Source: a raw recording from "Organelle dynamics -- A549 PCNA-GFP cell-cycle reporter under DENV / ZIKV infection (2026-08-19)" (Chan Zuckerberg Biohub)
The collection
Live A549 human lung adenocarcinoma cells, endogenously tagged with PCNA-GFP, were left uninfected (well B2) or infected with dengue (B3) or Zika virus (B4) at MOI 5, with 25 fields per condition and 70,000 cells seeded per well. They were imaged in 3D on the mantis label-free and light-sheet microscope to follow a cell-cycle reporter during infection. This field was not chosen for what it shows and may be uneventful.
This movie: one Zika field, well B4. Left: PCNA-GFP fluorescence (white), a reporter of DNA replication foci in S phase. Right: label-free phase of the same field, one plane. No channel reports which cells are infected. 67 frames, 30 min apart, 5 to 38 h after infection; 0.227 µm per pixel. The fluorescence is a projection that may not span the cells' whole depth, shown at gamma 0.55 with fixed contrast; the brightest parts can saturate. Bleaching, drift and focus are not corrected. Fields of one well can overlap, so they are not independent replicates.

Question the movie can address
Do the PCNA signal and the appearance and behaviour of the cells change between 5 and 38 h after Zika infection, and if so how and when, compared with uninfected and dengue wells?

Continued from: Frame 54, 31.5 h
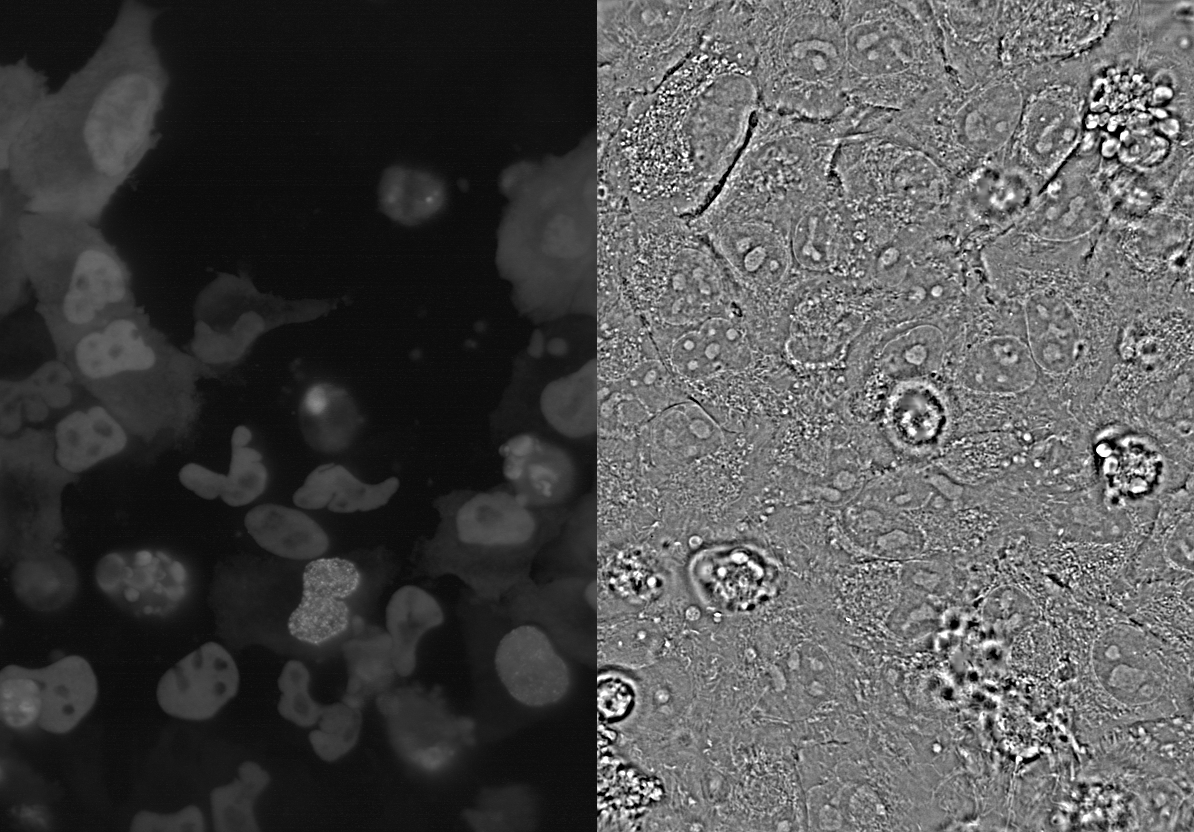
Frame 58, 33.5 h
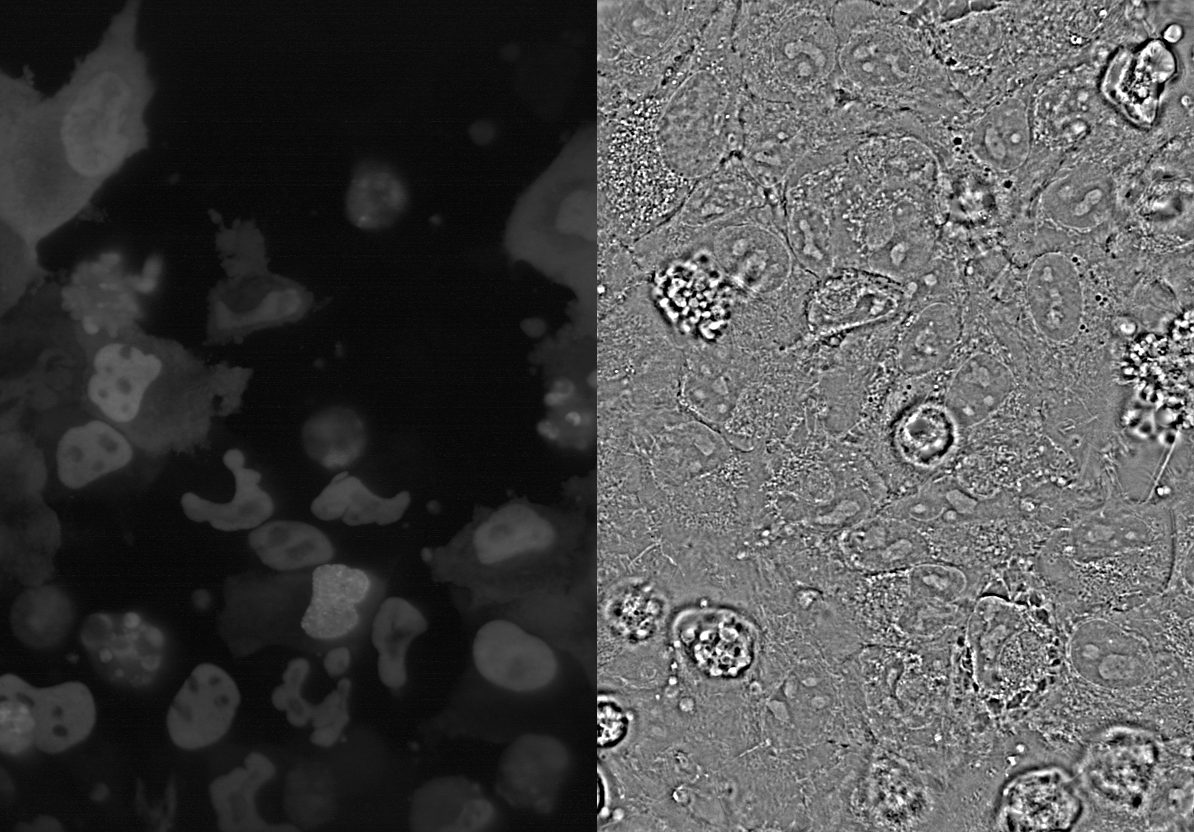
Apoptosis keeps removing cells with smooth nuclei, and I see no clear mitosis. In the left group, the uppermost nucleus was intact at 32.5 h; by 33 h it had condensed in a blebbing cell, and by 33.5 h only granular fragments remained. The blebbing sister beside the bilobed nucleus had left its site by 32 h, and the large dying cell low in the sheet had rounded and slid about 10 µm, so anchorage probably fails soon after blebbing.

The oval nucleus at the right cleared its last puncta by 32.5 h. In the bilobed nucleus, foci stay distinct through 32.5 h, then grow finer and less distinct without passing through coarse late-S clusters. The whole image softens slightly at 33 h, so S-phase exit is not established.

The largest nucleus, which lost its last foci around 10.5 h, has stayed smooth and undivided for 23 h while PCNA spread into its cytoplasm; other cells here divided 2 to 5 h after S, so this one has probably stopped in G2 or left the cycle.

Several horseshoe-shaped or lobed nuclei hold their shape for two hours with smooth PCNA. Kidney-shaped nuclei are described in Zika infection (PMC7354628), but lobed nuclei also persist in one uninfected field, so the shape alone is not diagnostic. The central cell is contracting again, probably under stress.

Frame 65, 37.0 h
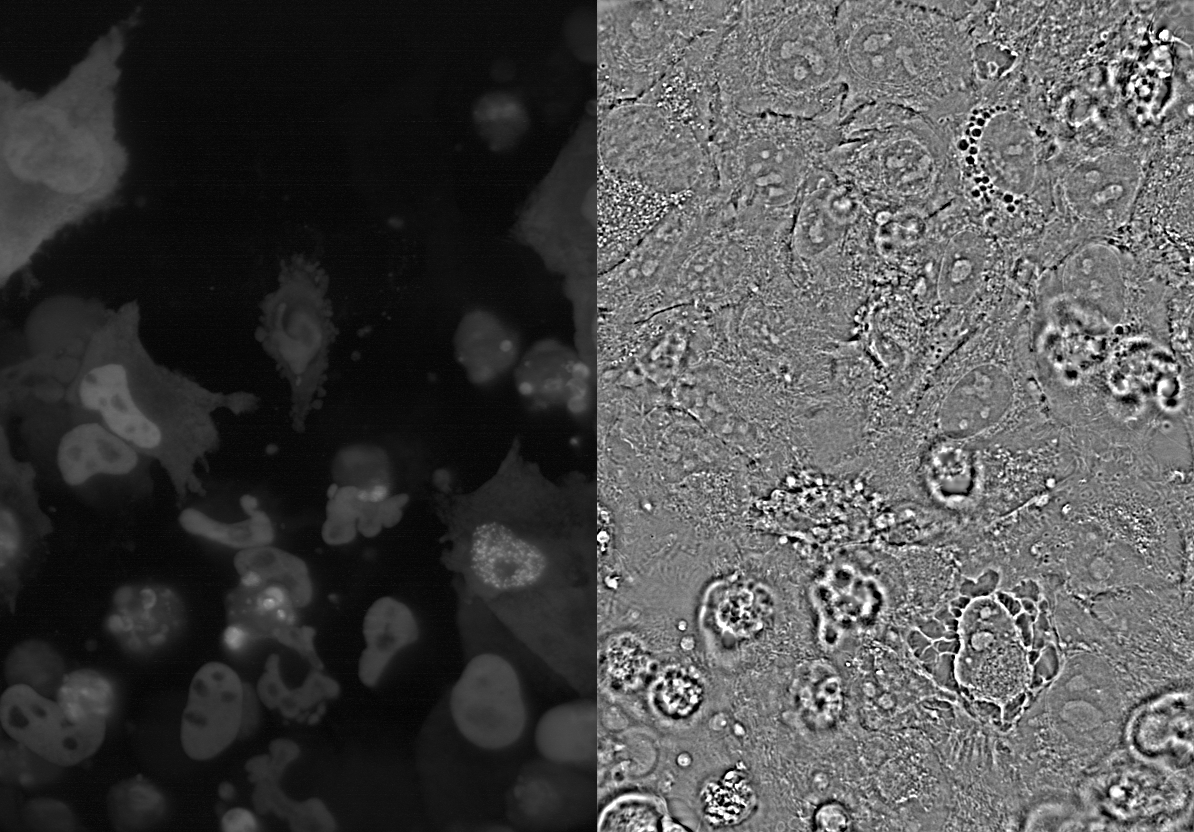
The replicating bilobed-nucleus cell dies, so its softened foci preceded collapse and should not be read as normal S-phase exit. By 34 h its nucleus had shrunk and brightened inside a granular, contracting cell; by 34.5 h PCNA lay in condensed fragments, consistent with apoptosis. The horseshoe-shaped nucleus, stable through 36.5 h, flattens by 37 h as its cell appears to become coarsely granular, probably also dying.

A survivor can still start S phase: the smooth nucleus at the right fills with PCNA foci between 36 and 36.5 h. I see no clear mitosis, although uninfected fields still divide at 34 to 36 h.

The cell around the kidney-shaped nucleus develops large clear compartments, expanding through 36.5 h, while its PCNA stays smooth. A dengue field has similarly honeycombed cells by this age and I find none in three uninfected fields, so virus-induced vacuolation, ER-derived in other work on Zika (PMC6971992), is more likely than simple retraction gaps. A PCNA-dim cell gathers a perinuclear crescent of dark vesicles, but an uninfected cell does the same and then enters S phase, so these are probably lipid droplets unrelated to infection.

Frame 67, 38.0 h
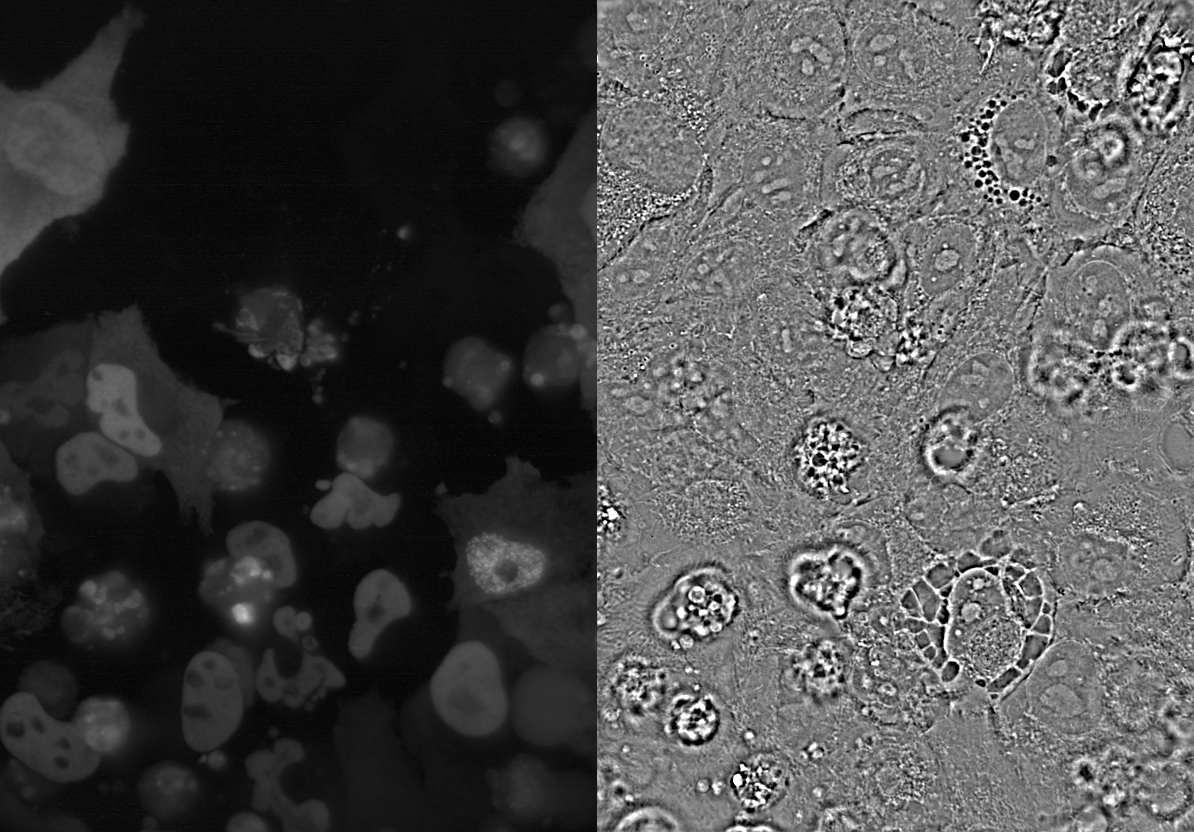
Two more cells complete the turn toward death, and both go quickly. The cell with the horseshoe-shaped nucleus, flattening at 37 h, had rounded into a granular ball with PCNA in scattered puncta by 37.5 h, confirming the suspected death. The central cell that had vacuolated, recovered and contracted again was blebbing by 37.5 h and breaking up by 38 h, so its earlier recovery was only temporary.

The right-hand nucleus keeps dense replication foci, so S phase continues even now, but I see no clear mitosis. The kidney-shaped nucleus stays smooth and intact while the surrounding compartments become more sharply partitioned. Fine fibres at that cell's margin through 37.5 h show it is still attached, so vacuolation and partial retraction may both contribute.

Overall, this field moved from frequent division to mostly apoptosis after about 24 h. Refractile, rounded bodies now cover about 8% of the field, against about 9% in a dengue field and under 1% in each of three uninfected fields, two of which were still dividing at 34 to 36 h. That fits viral cytotoxicity by either virus rather than stress shared by all wells. The fall in replicating nuclei is a weaker sign, because uninfected fields range from about one nucleus in six to about half.

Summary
These A549 cells cycle independently. PCNA clamps load onto replicating DNA as foci in S phase, rejoin the nucleoplasm when copying ends, and spread through the cell when the envelope breaks down in mitosis. At 5 and 9.5 h about half of PCNA-positive nuclei held foci. Most early cells passed every control point: two complete S phases lasted about 11.5 to 12 h, bulk foci dissolved within about 30 minutes, and at least eight cells entered mitosis 2 to 5 h later. The largest nucleus is an exception, smooth and undivided from 10.5 to 38 h. From about 14 h more nuclei became lobed or indented. A first probable death was complete by 20.5 h, then apoptosis-like blebbing spread from 24.5 h through replicating and smooth-nucleus cells. Two late replicating nuclei died in S phase, and a third lost its foci gradually without the coarse late pattern. After 25 h I saw one probable mitosis, at 28 h, yet one survivor entered S phase at 36 to 36.5 h.

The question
Partly answered. The clearest difference is death. By 38 h refractile, rounded bodies cover about 8% of this field and 9% of a dengue field, with 3 to 6% in a second Zika field over the last hours; three uninfected fields stay at or below about 2% throughout. Large honeycomb-like compartments appear in cells of this field and the dengue field but not in the uninfected ones. Late mitosis also differs: uninfected cells still divide at 34 to 36 h. By contrast, the fall in S-phase nuclei (about half at 5 h, one visible nucleus at 38 h) is not diagnostic, since uninfected fields at 38 h range from about one in six to about half. Slow return of PCNA to daughter nuclei also occurs without infection. No general early block appeared. Infected cells are unmarked and only one or two fields per virus were compared, so well-to-well effects remain possible; counts across all fields are needed.

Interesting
1. Nuclei become persistently lobed, some before death, as in the horseshoe-shaped one. About 45 to 50% of outlines were lobed here at 20 to 29 h, against 0 to 35% in uninfected fields, where one field also developed them late. Kidney-shaped nuclei with NS3 in the hollow are described in Zika infection (PMC7354628), and a microtubule cage encloses virus-filled vesicles and the nucleus in A549 cells (PMC13288479). The shape change is clear; its cause is uncertain. Stain for NS3 or E, ER, tubulin and vimentin.

2. Late replication may fail. PCNA foci normally grow to maximal granularity at the end of S (PMC5464964), as in early cells here, but the dumbbell, bilobed and oval nuclei never became coarse, and two of them died. Fork stalling, nucleotide shortage or dying-cell collapse could explain this. I am moderately sure of the pattern in three nuclei and unsure of infection's role. Test with EdU pulses, gamma-H2AX and a viral reporter, scoring coarse late S in uninfected wells.

3. Bulk foci collapse within about 30 minutes in early cells, while a few puncta last from under an hour to several hours. They could mark late heterochromatin synthesis or clamps unloaded slowly after it. The two-step pattern is well supported here; its meaning is open. Test with EdU pulses and ATAD5 depletion.

